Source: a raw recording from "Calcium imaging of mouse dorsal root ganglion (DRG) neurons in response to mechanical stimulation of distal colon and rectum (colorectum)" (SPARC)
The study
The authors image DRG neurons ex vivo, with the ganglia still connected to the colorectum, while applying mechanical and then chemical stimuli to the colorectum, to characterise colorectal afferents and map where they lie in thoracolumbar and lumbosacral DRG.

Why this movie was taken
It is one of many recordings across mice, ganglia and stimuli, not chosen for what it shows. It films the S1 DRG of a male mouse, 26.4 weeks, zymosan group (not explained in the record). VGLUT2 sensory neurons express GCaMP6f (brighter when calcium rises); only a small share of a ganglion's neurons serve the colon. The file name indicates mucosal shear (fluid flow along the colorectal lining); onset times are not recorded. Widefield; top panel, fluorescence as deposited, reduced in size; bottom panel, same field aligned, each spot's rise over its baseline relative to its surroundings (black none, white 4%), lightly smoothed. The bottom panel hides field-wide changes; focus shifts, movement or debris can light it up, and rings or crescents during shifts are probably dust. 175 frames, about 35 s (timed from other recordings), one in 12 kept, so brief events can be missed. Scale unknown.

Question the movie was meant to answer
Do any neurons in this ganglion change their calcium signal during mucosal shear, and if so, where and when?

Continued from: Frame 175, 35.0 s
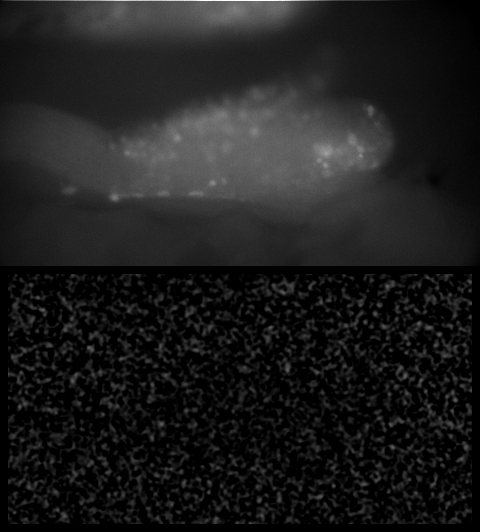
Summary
Each S1 sensory neuron has an axon branch toward its target, which for a few cells is the colorectum, and another toward the spinal cord. Spikes reaching the soma open calcium channels, and GCaMP6f brightens, then fades as calcium is cleared.

Here most VGLUT2 neurons stayed at resting calcium for about 35 s. A mid-ganglion neuron was already raised by about 2% at 0.0 s and cleared its calcium by about 1.5 s. One blurred soma on the upper flank, toward the rounded end, gained calcium from about 4 s, reached about 1.8% by 10 s, held it, and ended near 2.5%. The lower-margin site rose twice, peaking near 4.0 s and 8.9 s. The tissue was still until about 6.6 s, jumped to and fro from about 11 to 28.7 s, then settled. The crescents and streaks mid-ganglion and in the rounded-end cluster (such as 17.9 to 19.7 s) were rims of dust in the optics exposed by that movement.

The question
One neuron, on the upper flank, showed a lasting calcium rise during the recording (from about 4 s to the end). It is unlikely to be movement: it began while the tissue was still, neighbouring somata did not follow, and it kept its level as the tissue moved and settled. The same site also rose, by about 4% from roughly 13 s, in another shear recording of this ganglion, and did not rise in a distension recording at that focal plane, as a mucosal afferent would behave. But without an onset time, and with different delays in the two shear recordings, a shear response is likely rather than shown. The mid-ganglion neuron (0.0 to 1.4 s) probably fired spontaneously: its site also brightened early in a distension recording, before any movement. The lower-margin rises sit on a sharp edge and remain unresolved. Brief or deep responses could be missed.

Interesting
1. Bright somata crowd the rounded end, upper flank and tapering end, while the middle is paler. This may reflect somata packed around a core of axons, as in other DRG, or simply depth and focus. I am moderately confident in the pattern, less in its cause. Optical sections with a neuronal and an axonal marker would test it.

2. The upper-flank neuron's calcium climbs over seconds instead of in spikes. In DRG neurons, firing at about 8 per second merges into a raised level (PMC6513768), so sustained firing could do this; so could slow calcium entry or release without spikes, and one frame kept in twelve cannot tell them apart. Full-rate imaging in focus, with flow switched on and off repeatedly, or an electrode in the same cell, would.

3. Only one neuron looked spontaneously active, although inflammation can make afferents fire spontaneously in other studies. Zymosan may not have sensitised these neurons, or few of them serve the colon; in earlier tracing only about 3% of VGLUT2 neurons in L5 to S1 ganglia did (PMC6513768). This is a guess from one ganglion. Longer baselines in treated and control mice, with colon-traced somata, would test it.

